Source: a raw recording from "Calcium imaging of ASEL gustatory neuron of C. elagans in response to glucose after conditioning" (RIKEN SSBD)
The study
Adult C. elegans with the FRET calcium indicator YC2.60 in the taste neuron ASEL are fed overnight on NaCl-free plates with 100 mM glucose (conditioned) or none (naive), then imaged in a microfluidic device while glucose at the nose is stepped.

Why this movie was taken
It is one recording of many, made to compare naive wild type (control), conditioned wild type and conditioned unc-13(e51), a synaptic transmission mutant. This worm is conditioned wild type. Three panels show the same head field: CFP (left), YFP (middle; shared grey scale, gamma 0.65) and YFP/CFP ratio (right; blue 1.7 or less to red 3.4 or more, rising with calcium; brightness follows total fluorescence). Colour at dim edges or in autofluorescent tissue is not a calcium readout. There are 241 frames, about 0.545 s apart, over about 131 s, at 0.4 µm per pixel. Glucose goes from 15 to 0 mM at about frame 101 (about 54 s) and back to 15 mM at about frame 201 (about 109 s); these frames are inferred from the protocol. Images are background-subtracted and smoothed, without motion, bleaching or bleed-through correction; movement and focus also change brightness.

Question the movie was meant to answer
Does the ASEL calcium signal change when glucose is removed or returned in a conditioned worm, and if so when and in which direction?

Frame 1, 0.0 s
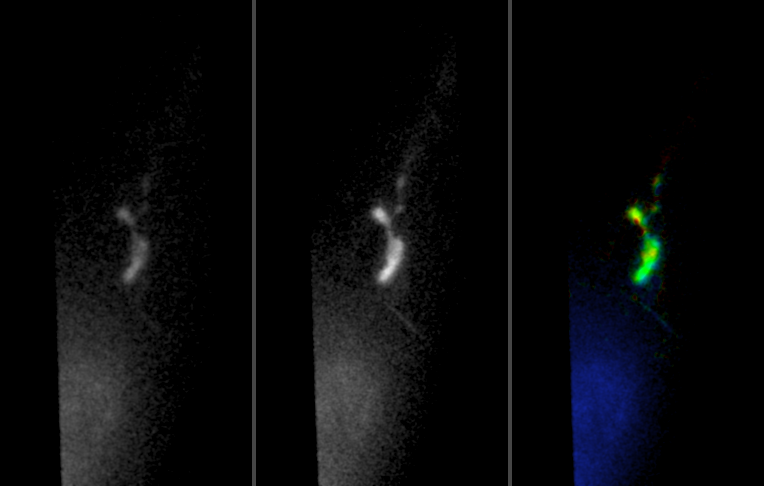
The gustatory neuron ASEL sits in the head of a conditioned wild-type worm, with 15 mM glucose presumably at its nose. Its large, bright, elongated part is probably the cell body, and the faint, beaded process leading toward the nose fits its dendrite, whose ciliated tip samples the outside. A smaller bright lobe on a thin neck may be axon in the nerve ring, where ASEL makes synapses. The diffuse signal behind has a low ratio and is probably gut autofluorescence.

In other work, a NaCl rise excites ASEL through receptor guanylyl cyclases, cGMP and TAX-2/TAX-4 channels, and depolarization then lets calcium in. How glucose reaches this pathway, directly or through other neurons, is not shown here. In YC2.60, calcium binding brings CFP and YFP into closer FRET contact, raising YFP/CFP.

The experiment asks whether overnight glucose without NaCl changes how ASEL reports glucose removal and return; unc-13 worms test for a need for synaptic transmission.

For now, ASEL holds a mid-range ratio, roughly 2.5, with somewhat higher patches in the cell body and lobe. One frame cannot show whether this is steady rest or ongoing activity, but it leaves room for change in either direction. Ratios along the dim dendrite are unreliable.

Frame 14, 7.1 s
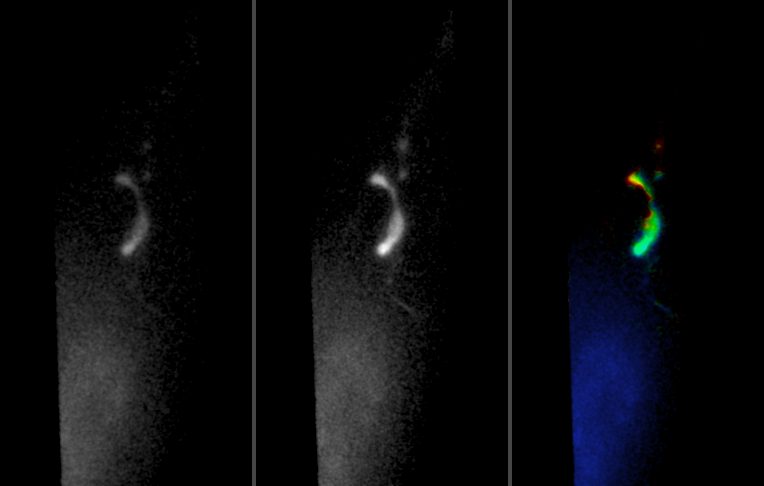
ASEL's calcium is not perfectly flat even though glucose has presumably not changed. The cell-body ratio holds near 2.5, rises slightly with higher patches around 2 to 3 s, and then eases to about 2.3 by 7 s, lowest at the end farthest from the nose. If real, this is a small drop in resting calcium, with pumps and exchangers probably clearing slightly more than channels admit. It could reflect spontaneous activity, settling after illumination began, or input from other neurons, and the movie cannot separate these.

The worm also moves its head forward, carrying ASEL with it and drawing the neck between lobe and cell body into a longer curve. The lobe's highest ratios now hug one edge with lower values opposite, the pattern expected from slight CFP/YFP misalignment, so this is not good evidence of separate calcium signalling in the presumed axon. Later glucose responses should exceed this unprompted drift.

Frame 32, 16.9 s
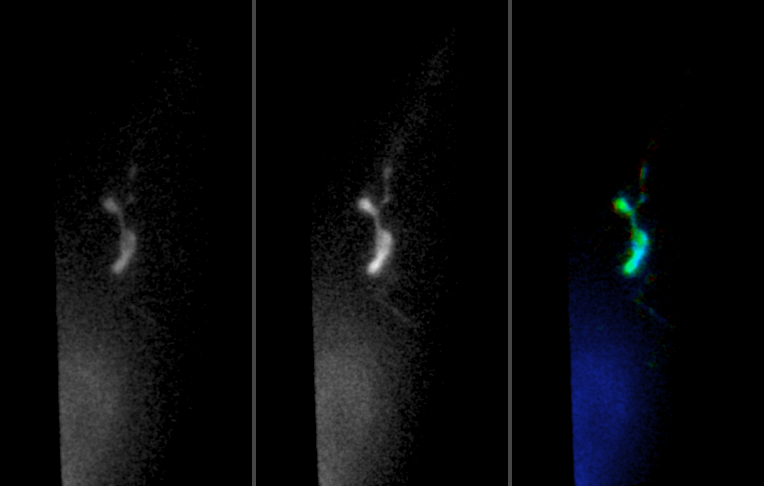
ASEL's resting calcium dips and partly recovers while glucose is presumably still 15 mM. The cell-body ratio falls from about 2.35 at 7 s to about 2.1 by 10 to 12 s and is lowest, near 2.05, at about 13.6 s. It then returns to about 2.4 within two seconds and eases to about 2.3 by 16.9 s. The fall therefore continues the earlier decline, but the rebound argues against simple bleaching or one-way settling.

If this is calcium, entry probably fell briefly below clearance and then picked up again, through membrane-potential fluctuation or input from other neurons. The head keeps shifting back and forth, so focus and channel registration remain alternatives, although low ratios occur in both forward and withdrawn positions.

The presumed axonal lobe falls and recovers roughly with the cell body, and its strong high-ratio edge fades, supporting the misalignment reading. This baseline now wanders by about 0.3 to 0.4 ratio units, so a glucose response must be larger, more sustained or clearly step-locked.

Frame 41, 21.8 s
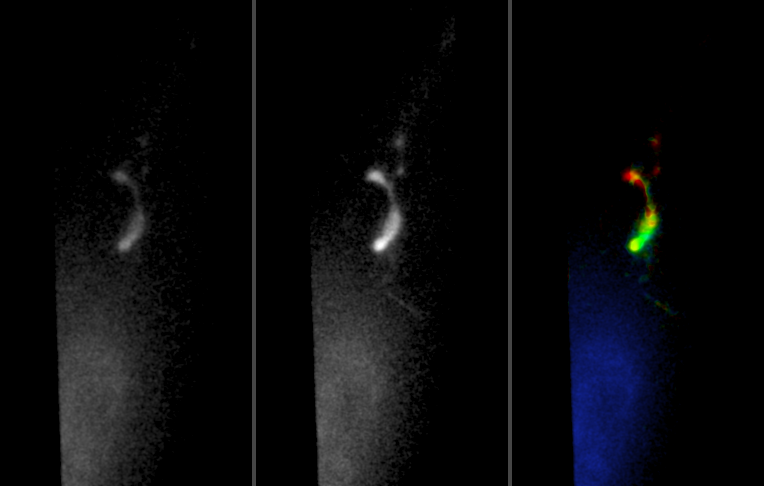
ASEL now produces a clear calcium rise with no scheduled glucose change. The cell-body ratio stays near 2.2 until 17.5 s, climbs to about 2.7 by 18.6 s, peaks around 2.9 to 3.0 at 19.6 to 20.2 s, then eases to about 2.7. CFP dims while YFP holds its brightness, as expected from increased FRET, and the gut's ratio stays low, which argues against a global illumination change. Most of the rise also comes before the head's larger forward shift, so movement alone is an unlikely cause.

A fast rise and slower fall suggest that depolarization opened calcium channels, probably voltage-gated ones, and that clearance is now catching up. The trigger could be intrinsic activity, input from other neurons or an unrecorded change at the nose.

The presumed axonal lobe rises too and still looks high at 21.8 s as the cell body falls, but its uneven edges make separate axonal timing uncertain. Unprompted swings now reach about 0.7 ratio units, more than the earlier 0.3 to 0.4, so timing relative to the glucose steps matters more than amplitude.

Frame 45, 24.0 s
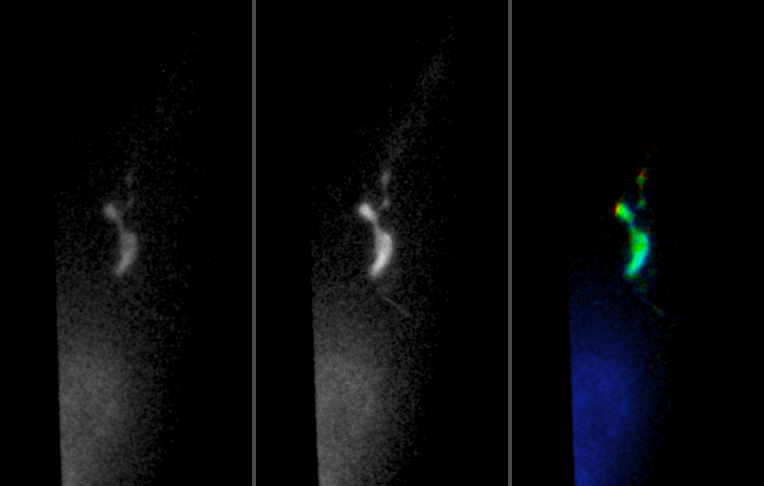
ASEL's unprompted calcium transient is now ending. The cell-body ratio drifts from about 2.7 at 21.8 s to about 2.55 by 23.5 s, then drops to about 2.35 at 24.0 s, close to where it stood before the rise. The gut's ratio stays low and steady. Calcium entry has probably subsided as the membrane repolarized, letting pumps, exchangers and buffers bring the level down; YC2.60's high affinity and slow calcium release may also stretch the visible decay.

The head pulls back and the neck shortens over the whole interval, and the cell body makes its largest single shift with the last drop, so focus could contribute there. CFP brightens while YFP hardly changes, however, which is what a loss of FRET predicts and a simple loss of focus does not.

The presumed axonal lobe also falls, from about 3.3 to about 2.5, still with one high edge. It trails the cell body by roughly half a second, but that is one frame. Glucose has presumably stayed at 15 mM, so ASEL can complete a rise and fall lasting about 6 s without a step.

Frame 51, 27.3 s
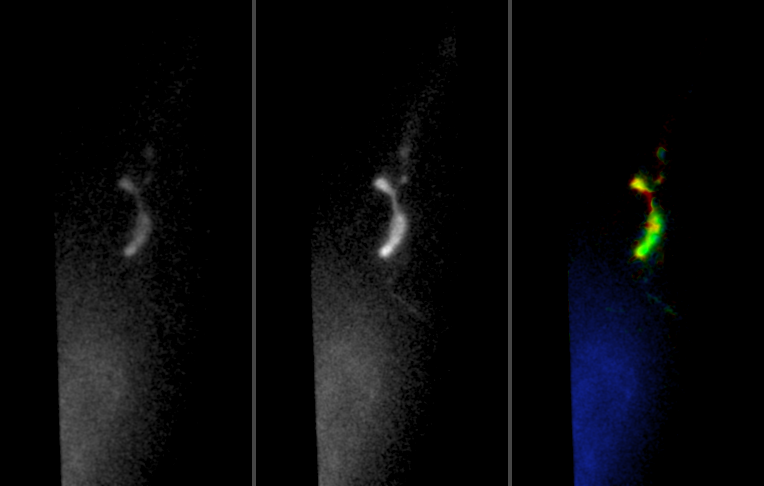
ASEL starts a second unprompted calcium rise almost as soon as the first has ended. The cell-body ratio stays near 2.3 to 2.4 through 24.6 s, reaches about 2.6 by 25.7 s, peaks near 2.8 around 26.7 s, and is only slightly lower at 27.3 s. CFP dims while YFP stays bright, and the gut's ratio remains low, so increased FRET fits better than a global illumination change. Probably the membrane depolarized again and calcium entry outran clearance.

The nose-facing part of the cell body rises first, with the rear end following by about half a second. The presumed axonal lobe rises together with the cell body rather than ahead of it, so this gives no sign that calcium enters first on the axonal side. Depolarization arriving along the dendrite could favour the front end, where other work places the L-type channel EGL-19 in dendrite, cell body and axon [PMC6401061]; the highest values still hug the concave edge, so misalignment may exaggerate the gradient.

The rise begins before most of the forward head movement, yet both transients accompany such movement. Motor-related input, or a focus effect, therefore remains possible. With peaks about 7 s apart under presumably constant glucose, ASEL now looks repeatedly active rather than quiet.

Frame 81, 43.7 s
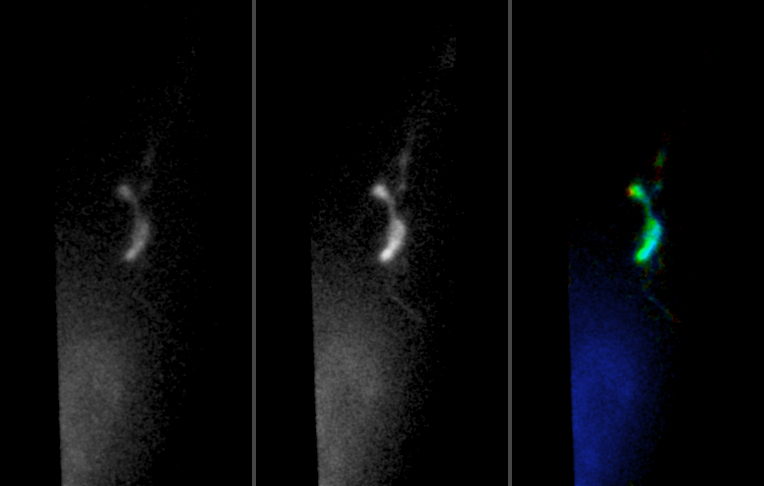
ASEL keeps cycling between high and low calcium while glucose is presumably still 15 mM. The second rise turns into one prolonged elevation: the cell-body ratio ripples between about 2.65 and 2.9 from 26 s to about 34 s without returning to baseline. It is down to about 2.35 by 35.5 s, up to about 2.7 at 38.2 s, then near 2.2 to 2.3 from 40.4 to 43.7 s. CFP and YFP change in opposite directions and the gut stays low, so FRET is changing. Probably repeated depolarization admits calcium, and clearance follows, but intrinsic rhythm and synaptic drive cannot be told apart.

Head position now looks a weaker explanation: ASEL sits similarly withdrawn at 32.8 and 43.7 s, yet its ratio is high in one and low in the other. Motor-linked input remains possible.

The presumed axonal lobe keeps a higher ratio than the cell body at every level of activity, so its high value at 35.5 and 40.9 s does not by itself mean slow decay. It trails the fall near 34 s by just under a second, but not the fall near 40 s. ASEL thus approaches glucose removal, about 10 s away, from a low phase of an active baseline.

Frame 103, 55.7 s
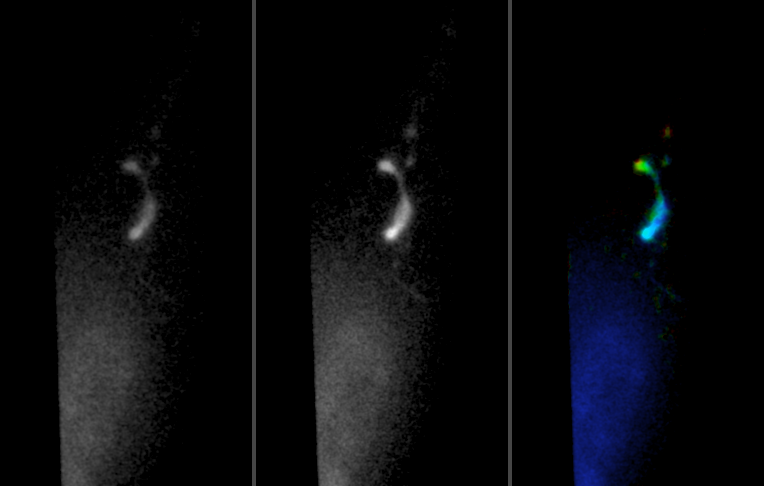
ASEL spends most of this interval in a quieter, lower-calcium phase, then makes one small rise and fall just before the expected glucose removal at about 54 s. The cell-body ratio is near 2.0 from 45.9 to 50.2 s, climbs to about 2.4 at 52.9 s, is already back near 2.2 by 54.0 s, and is about 2.05 at 55.7 s. ASEL shifts little during this rise and fall, and the gut stays low, so a calcium change is the better reading.

Both the rise and the first half of the fall come before the inferred step, so glucose removal probably caused neither. The rest of the fall looks like ordinary clearance, as after earlier transients. In other recordings of this set, conditioned, naive and unc-13 alike, ASEL's ratio jumps within about a second of this frame; that supports the inferred timing and makes the lack of a jump here notable.

The nose-facing part of the cell body again rises before the rear, by about a second, and the presumed axonal lobe trails the cell body's fall by about as long. ASEL enters zero glucose with low cell-body calcium, and no removal response is visible yet.

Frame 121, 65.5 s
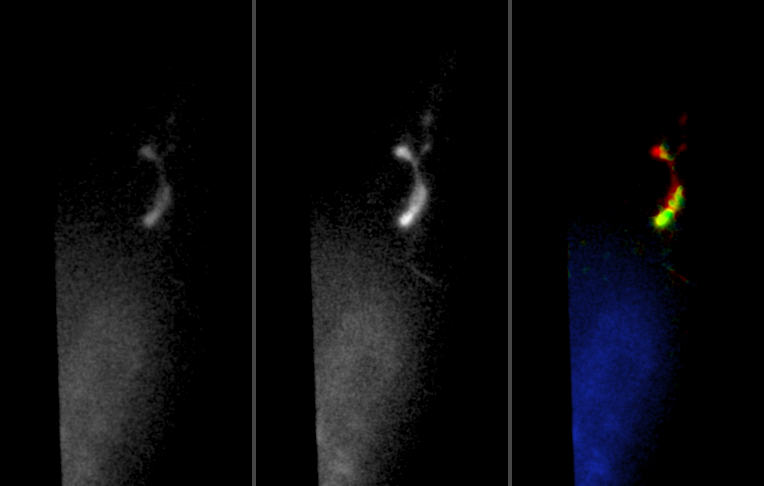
ASEL's calcium rises and stays high a few seconds after the expected glucose removal, making this the first candidate removal response. The cell body dips to about 1.9 at 57.3 s, starts up between 57.9 and 58.4 s, reaches about 2.4 by 59.0 s, and then holds between about 2.55 and 2.9 from 60 to 65.5 s. CFP dims while YFP stays bright, the gut stays low, and the elevation persists as the head moves back and forth, so movement is an unlikely cause.

Depolarization is probably sustaining calcium entry against clearance. Onset comes about 4 s after the inferred step, whereas ASEL in other recordings of this set starts up within about a second and reaches well above its own earlier peaks. Here the peak is no higher than earlier unprompted rises. Late arrival of the solution, a weak or slow response in this worm, or a coincidental spontaneous rise would all fit.

The presumed axonal lobe bottoms out near 2.3 with the cell body at 57.3 s, then rises above 3 almost together with it, though misalignment exaggerates its outer edge.

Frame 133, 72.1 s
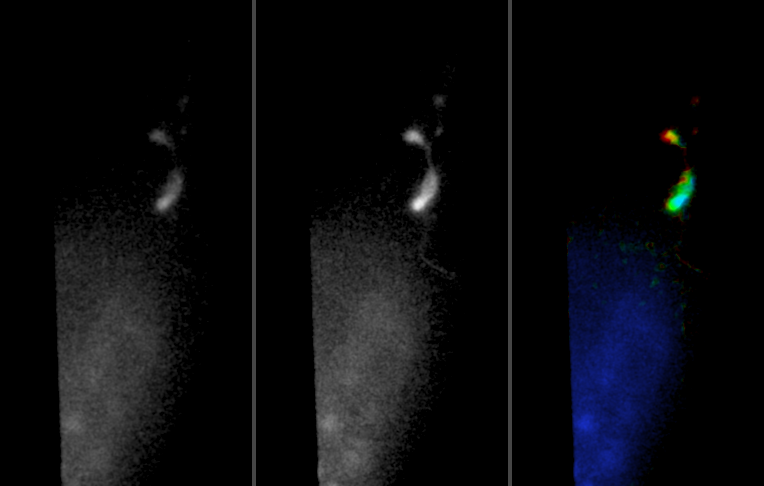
ASEL's calcium peaks and then falls, so the candidate removal response is transient rather than a lasting state in zero glucose. The cell-body ratio edges up to about 3.0 at 66.6 to 67.7 s, drops to about 2.65 by 68.8 s and about 2.4 by 69.9 s, then eases to about 2.3 by 72.1 s. ASEL barely shifts during the steep part of the fall, CFP recovers relative to YFP and the gut stays low, so falling calcium is the better reading. Entry has probably waned as the membrane repolarized, leaving clearance to dominate; adaptation to glucose removal would look the same.

The elevation lasted roughly 10 s and peaked at about the same ratio as the transient at 20 s. The plateau at about 26 to 34 s, before the step, lasted nearly as long, so neither size nor duration marks this as a glucose response.

The presumed axonal lobe falls with the cell body, from above 3.5 to about 2.9 to 3. It remains higher because it runs higher throughout, so this fall gives no sign of slower axonal decay.

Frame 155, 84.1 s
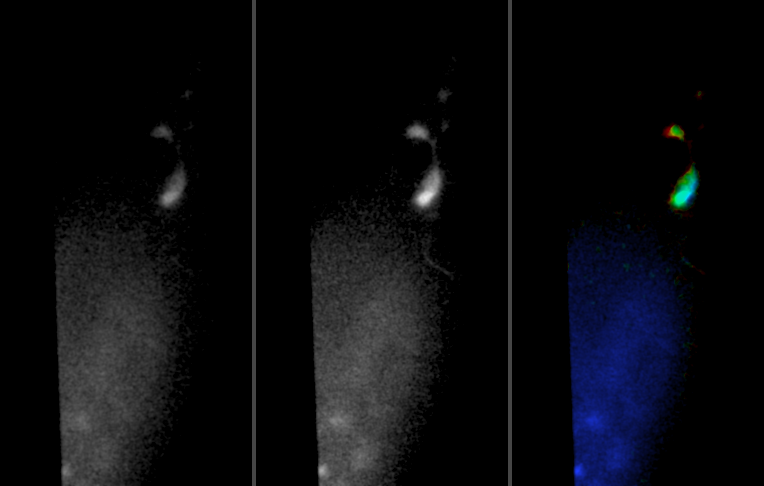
ASEL resumes cycling in zero glucose, so removal neither silences it nor holds its calcium high. The cell-body ratio climbs from about 2.2 to 2.4 by 74.2 s, reaches about 2.7 at 78.1 s, dips to about 2.5 at 80.2 s, returns to about 2.7 to 2.8 at 81.9 s, and falls to about 2.15 by 84.1 s. CFP dims at the high points while the gut stays low, and the cell body sits in nearly the same place at 78.1 and 84.1 s, so movement does not explain the swings. Probably brief depolarizations renew calcium entry before clearance finishes, whether from intrinsic excitability or synaptic drive.

These rises resemble those in 15 mM glucose, further weakening the case that the 59 to 68 s elevation was a specific removal response.

The presumed axonal lobe rises with the cell body and again stays higher, near 2.6 in its centre at 84.1 s; the nose-facing end also leads at 75.9 s, though misalignment still inflates both edges.

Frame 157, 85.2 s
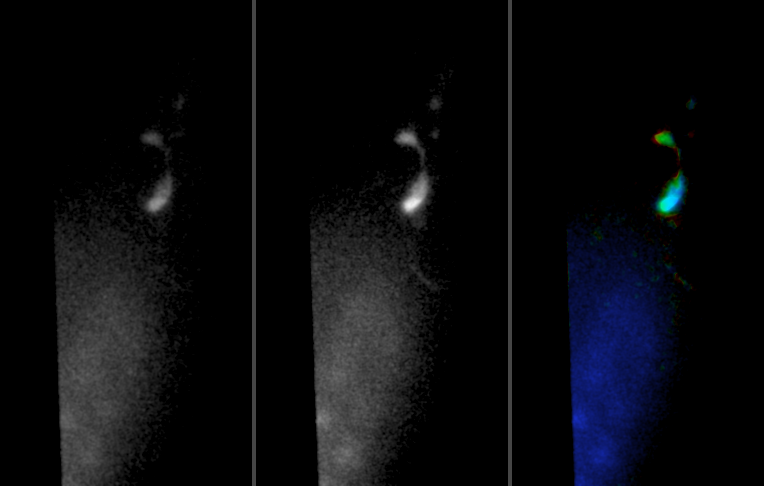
ASEL is finishing the decline of its latest calcium rise in zero glucose. The cell-body ratio eases from about 2.25 at 84.1 s to about 2.1 at 85.2 s, near the low level seen between earlier transients. The steep part of the fall was already over, so this slow tail probably reflects clearance approaching a balance with resting entry, stretched by YC2.60's slow release of calcium. The change is small, and the head pulls back as it happens, so focus could contribute.

The presumed axonal lobe falls too, from about 2.8 to about 2.55, and keeps its usual margin above the cell body. That margin is present in high and low phases alike, so it looks more like a standing difference between compartments, or in how each is imaged, than calcium that lingers. With glucose presumably at zero for about 30 s, a return to nearly the same trough gives no sign that removal has shifted ASEL's resting calcium.

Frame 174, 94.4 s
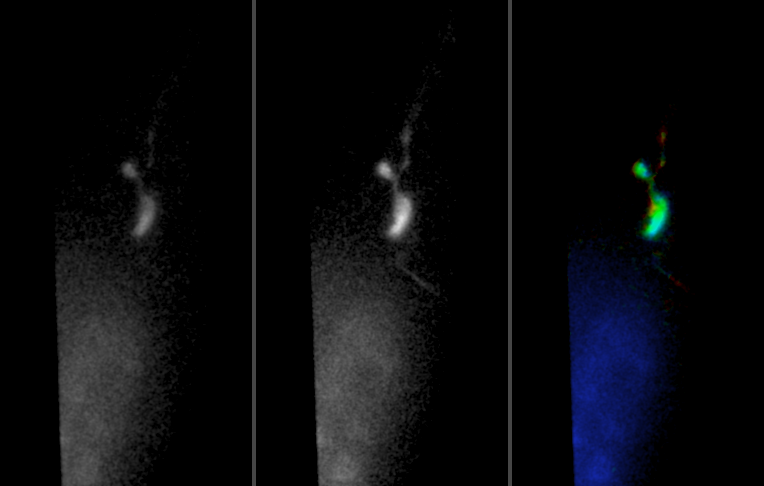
ASEL rests in a low-calcium phase through most of this interval, then starts another rise in zero glucose. The cell-body ratio stays near 2.1 to 2.3 until 89.0 s and sinks to about 1.9 at 91.2 s, matching the trough at 57.3 s. It turns up to about 2.1 by 92.8 s and reaches about 2.35 at 94.4 s, with the nose-facing part again highest. Entry probably lapsed long enough for clearance to bring calcium down, before depolarization reopened channels. Because this trough is no deeper than the one just after the step, and a comparable quiet spell preceded the step, some 37 s in zero glucose has not visibly changed ASEL's floor.

The presumed axonal lobe drifts down with the cell body, from about 2.7 to about 2.15 at the same moment, 91.2 s. It keeps its higher ratio on the way but does not reach its low point later.

Most of the new rise accompanies a head withdrawal, whereas the first two rises accompanied forward movement. Calcium therefore does not follow one movement direction, though focus or motor-related input may contribute.

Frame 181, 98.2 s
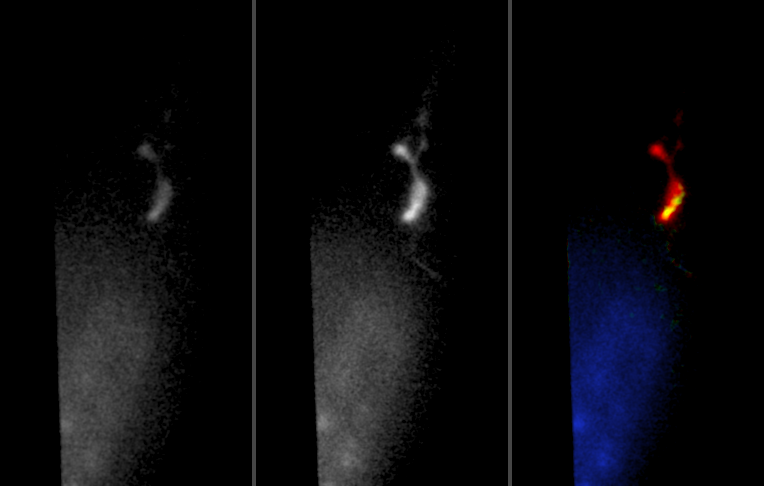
ASEL's new calcium rise builds into the largest yet, about 44 s after glucose removal and some 11 s before its return, so neither step triggers it directly. The cell-body ratio climbs steadily from about 2.35 to 2.85 by 96.1 s, reaches about 3.1 by 97.2 s and roughly 3.1 to 3.2 by 98.2 s, with no fall yet. CFP dims while YFP stays bright, the gut stays low, and the rise begins before most of the forward head movement. Stronger or longer depolarization is probably driving calcium entry past clearance; the preceding pause may have let channels recover, or zero glucose may slowly raise excitability.

The nose-facing part is higher than the rear at each moment, but both climb together after the first frames, so this rise does not spread visibly along the cell body. The presumed axonal lobe now reaches the top of the scale across its width, which misalignment alone would not readily produce; it follows the cell body by about half a second.

So high a peak, directly after a trough as low as any before, argues against a slow drift of the reporter as the source of these swings.

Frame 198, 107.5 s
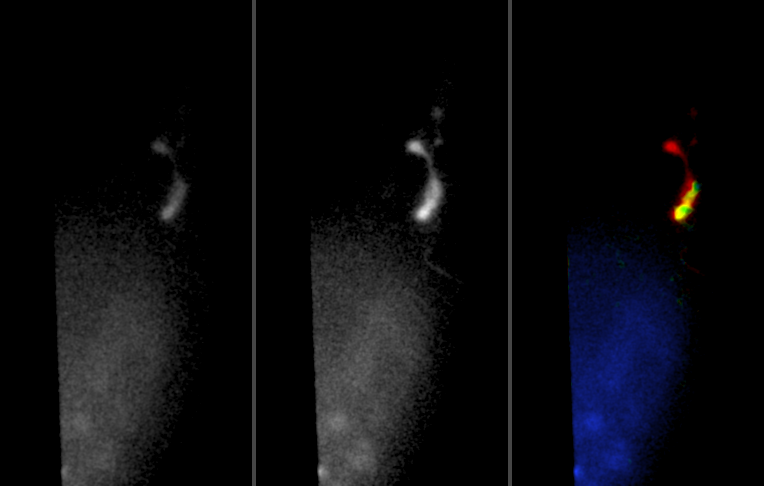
ASEL holds its calcium high instead of completing another brief transient, so this late zero-glucose rise becomes the longest elevation so far. The cell-body ratio peaks near 3.4 at 99.3 s, stays around 3.1 to 3.3 through 102.6 s, dips to about 3.0 at 104.3 s, recovers to about 3.25 by 106.4 to 107.0 s, and drops to about 2.9 to 3.0 at 107.5 s. ASEL lies in nearly the same place at 99.9 and 104.3 s while CFP brightens relative to YFP and the gut stays low, so position alone does not explain the dip. Probably repeated or sustained depolarization keeps renewing calcium entry before clearance finishes.

The presumed axonal lobe stays near the top of the scale, apart from a smaller dip at 104.3 s.

My conclusion at 84.1 s that removal does not hold calcium high was too broad: a delayed rise in excitability is possible, though spontaneous variation remains an alternative. ASEL therefore approaches glucose return, about 1 to 2 s away, high but just starting to fall, so a later fall alone would be ambiguous.

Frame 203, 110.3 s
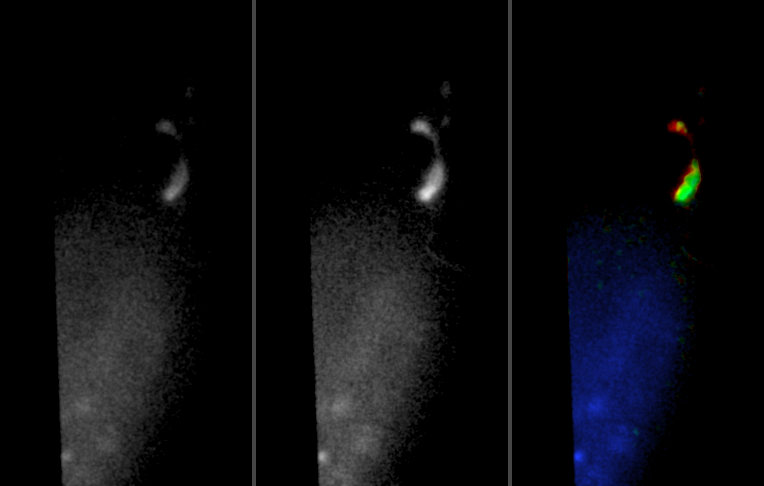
ASEL's long calcium elevation keeps subsiding across the expected glucose return at about 109 s, with no sharp change at the step. The cell-body ratio falls from about 2.9 to 3.0 at 107.5 s to about 2.75 by 108.6 s, before glucose is due, then to about 2.5 to 2.6 by 110.3 s. CFP brightens relative to YFP, the gut stays low, and much of the decline precedes the head's larger forward shift, so falling calcium fits better than movement. Entry is probably waning while clearance gains, at about 0.2 ratio units per second, much as at the end of earlier transients.

The presumed axonal lobe also leaves the top of the scale, with lower values appearing on one side while the other stays high. It remains above the cell body, as it has throughout, and misalignment shapes that split.

Because the fall began nearly 2 s before the inferred step, glucose return probably did not start it, unless solution arrived early. In other recordings of this set ASEL's ratio also declines once glucose returns, over 10 s or more, so return could still be adding to a fall already under way.

